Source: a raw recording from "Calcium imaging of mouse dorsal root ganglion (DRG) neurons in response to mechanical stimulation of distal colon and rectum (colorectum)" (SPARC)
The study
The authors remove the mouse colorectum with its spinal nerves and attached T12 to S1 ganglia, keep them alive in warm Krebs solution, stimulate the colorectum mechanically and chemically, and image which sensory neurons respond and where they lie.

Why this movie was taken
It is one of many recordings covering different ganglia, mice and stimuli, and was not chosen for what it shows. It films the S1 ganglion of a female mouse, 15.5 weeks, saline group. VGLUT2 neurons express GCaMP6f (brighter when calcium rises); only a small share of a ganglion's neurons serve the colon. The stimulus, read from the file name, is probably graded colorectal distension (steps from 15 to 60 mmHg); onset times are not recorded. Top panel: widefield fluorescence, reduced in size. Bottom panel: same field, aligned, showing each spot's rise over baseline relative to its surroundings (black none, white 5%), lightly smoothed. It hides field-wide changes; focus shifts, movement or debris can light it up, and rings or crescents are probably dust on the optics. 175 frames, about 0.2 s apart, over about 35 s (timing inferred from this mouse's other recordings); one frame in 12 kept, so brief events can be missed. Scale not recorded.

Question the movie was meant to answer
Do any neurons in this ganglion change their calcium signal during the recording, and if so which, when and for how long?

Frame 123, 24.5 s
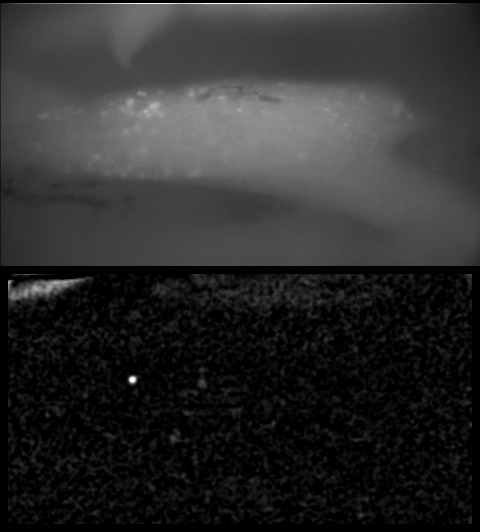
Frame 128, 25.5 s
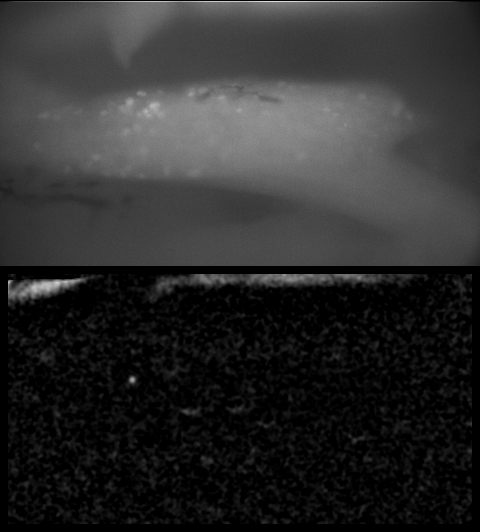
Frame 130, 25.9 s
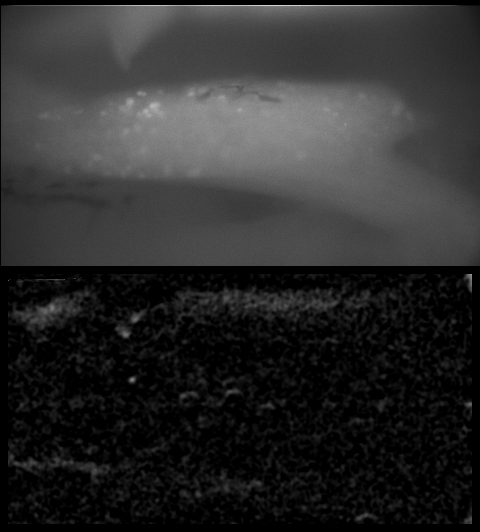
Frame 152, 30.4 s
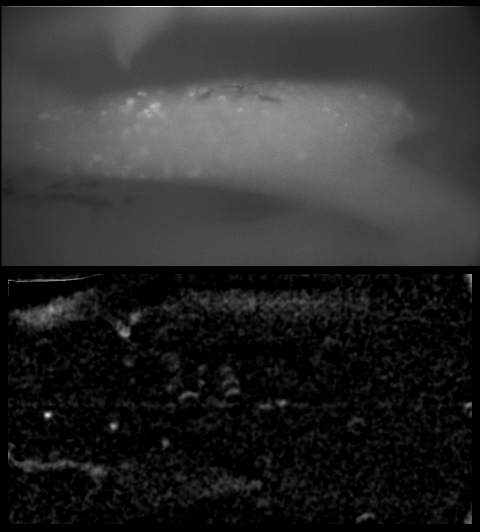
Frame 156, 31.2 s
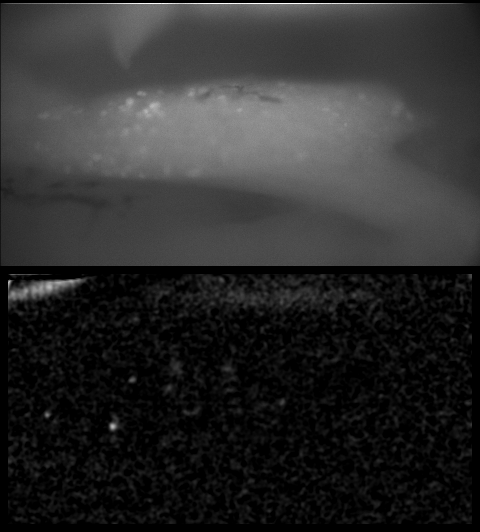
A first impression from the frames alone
A stretch-following neuron drops out about 2 s into the fourth, largest hold. Seen: this soma brightened in the first three holds and declined only slowly in the third. In the fourth it peaks near 26.9 s and is nearly lost by 28.2 s, while the displacement and dust arcs hold steady and the tapering-end and farther interior cells stay lit. Steady displacement makes movement a poor explanation for the fall. Established: somatic calcium follows spikes that reach the soma. Inference: fast adaptation, depolarisation block at the ending or conduction failure at the axon's T-junction at high drive. A low-threshold afferent that goes quiet at noxious pressure would alter how intensity is coded. My notes report a similar loss in this ganglion's other distension recording.

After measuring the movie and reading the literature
One stretch-sensing gut neuron quiets at fourth stretch
One sensory neuron, in one mouse, stays active through three mild-to-medium stretches of the colon but loses most or all of its calcium signal within about 2 to 3 seconds of the fourth and probably strongest stretch, in both recordings of that stimulus, although it can stay active for about 20 seconds during fluid flow.

First, what could not be tested: steps always ascend, pressure is not logged and spikes were not recorded, so dependence on pressure, and the mechanism, remain inference. The count is one cell, in 2 of 2 distension runs of one ganglion. Two other stretch-following cells there, and one in another mouse's L6 ganglion, keep their signal.

Neurons that feel the colon stretch are expected to keep firing as stretch grows. This one lights up in four successive 5-second holds, by the published protocol probably 15, 30, 45 and 60 mmHg. In the first three it keeps 84 to 97% of its peak; in the fourth it falls to 39%, with small rebounds. So the first reader saw correctly, but the loss is not complete in this movie and a milder decline already shows in the third hold.

The fall is in the raw image, where the soma dims and its surroundings do not, and does not depend on how the cell is outlined. Movement is a real worry in the main movie, because edges shift and displacement settles at about the time of the fall. It is not in the second run, where displacement is constant, the difference map is clean, and the cell goes fully back to rest: 91, 92, 73, then 4% of peak. The signal falls as fast as after pressure release, which suggests that spikes stop (inference).

The most useful new evidence is shear run lyr1_3. There the cell holds about 5% for some 20 s. Its summed calcium reaches 108 %.s, against 46 and 49 before the fourth hold, and in none of 79 windows as long as a hold does it drop below 88% of peak. So time, saturation or summed calcium alone does not explain the drop-out. Against this, the cell was not active in the other shear run, and calcium hides high firing rates, so fatigue from faster firing stays open.

The best reading, at about 55%, is that strong stretch reversibly silences the ending or peripheral axon through adaptation, inactivation or unloading; these cannot be told apart. Fatigue from step order is the main rival.

The passages read of the source paper and its predecessor classify cells by the steps they answer and do not describe drop-out within a step; Figure 6B, not available, could show one. The nearest work opened is a bladder preprint with a rare afferent that fires at rest and is inhibited by noxious stimuli. What is left as new is one colorectal cell that sustains its signal at lower steps but not at the top. Shuffled steps with axonal recording would decide.

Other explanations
1. Step-order or use-dependent fatigue, rather than pressure itself (about 25%). For: always the fourth step; decline starts in hold 3; hold 4 peak already reduced in lyr1_2. Against: twice the summed calcium in shear without decline. Not excluded: spike rate in the holds may be higher than calcium shows.
2. Focus or movement (about 7%). For: main movie has sub-pixel motion and edge residuals, its displacement index toggles until frame 139, about when N falls, and a spot at (102,200) by the dark streaks falls too. Against: in the repeat displacement is constant and the difference map is clean.
3. Dust shadow or neuropil correction (about 2%). Against: ring unchanged, arcs steady, uncorrected soma falls, independent of ring choice.
4. Conduction failure at the T-junction (about 5%). The published failures I read are spikes missing in the dorsal root (PMC9847955), which need not silence the soma.
5. Calcium extrusion or indicator limits with firing continuing (about 6%). Against: higher plateau held in shear.
Percentages are judgements.

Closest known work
Nearest: PMC13254814 (opened in passages; bladder preprint): type II afferents plateau with pressure, and a rare fourth class fires constitutively and is inhibited by noxious stimuli, not studied further. Same: firing lost at noxious pressure. Differs: N is silent at rest in these runs and is excited by stretch at every step, dropping out only within the top one; colon, not bladder.
PMC7991386 (opened): same preparation and steps; no drop-out described in the passages read. PMC6513768 (opened): same method, 791 neurons, Figure 3B shows distension traces; threshold classes only. It found no muscular-mucosal cells in S1; N answered distension and 1 of 2 shear runs, but tissue shifted in that shear run, so stretch may have driven it. PMC3791392 (opened in passages): maintained colon stretch gives continuous discharge in rectal afferent endings; no graded overload. PMC9847955 (opened in passages): T-junction filtering with GABA; different site. PMC4686302 and PMC3403366 (abstracts only): T-junction model; adaptation versus depolarisation block in dopamine neurons.
LEFT AS NEW: one colorectal afferent that sustains its signal at lower steps and in flow but not at the top step. Adaptation of stretch afferents as such is ordinary. The search covered open papers only.

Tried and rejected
Re-registration of the top panel jumped by about +/-0.3 px and was not used; traces use the panel as supplied, already aligned. A screen for other cells flagged L6 (101,260), (133,280), main (175,151), (156,54) and lyr1_2 (160,112); raw traces are spontaneous, suppressed by stretch or too weak to follow the steps, so none is counted. (102,200) falls with N in main but sits by the dark streaks and shows only a weak, held rise in lyr1_2; not counted. That lyr1 and lyr2 are simultaneous focal planes was rejected.
PROCESSING: could it be made by the display? The panel is smoothed, relative to surroundings and clipped at zero, so I measured the unsmoothed top panel; the fall is there and does not depend on radius or ring. One frame in 12 is kept and the picture is reduced: this hides single spikes and can miss brief bursts, but cannot by itself turn a sustained plateau into 2 s or more at rest. Widefield light from other depths could dilute the signal, not switch it off. The late/peak index is biased below 1 by noise in weak cells (taper in lyr1_2 hold 1 gives -0.45), so it is read only where the peak is well above noise.
One search failed because the limit was reached.

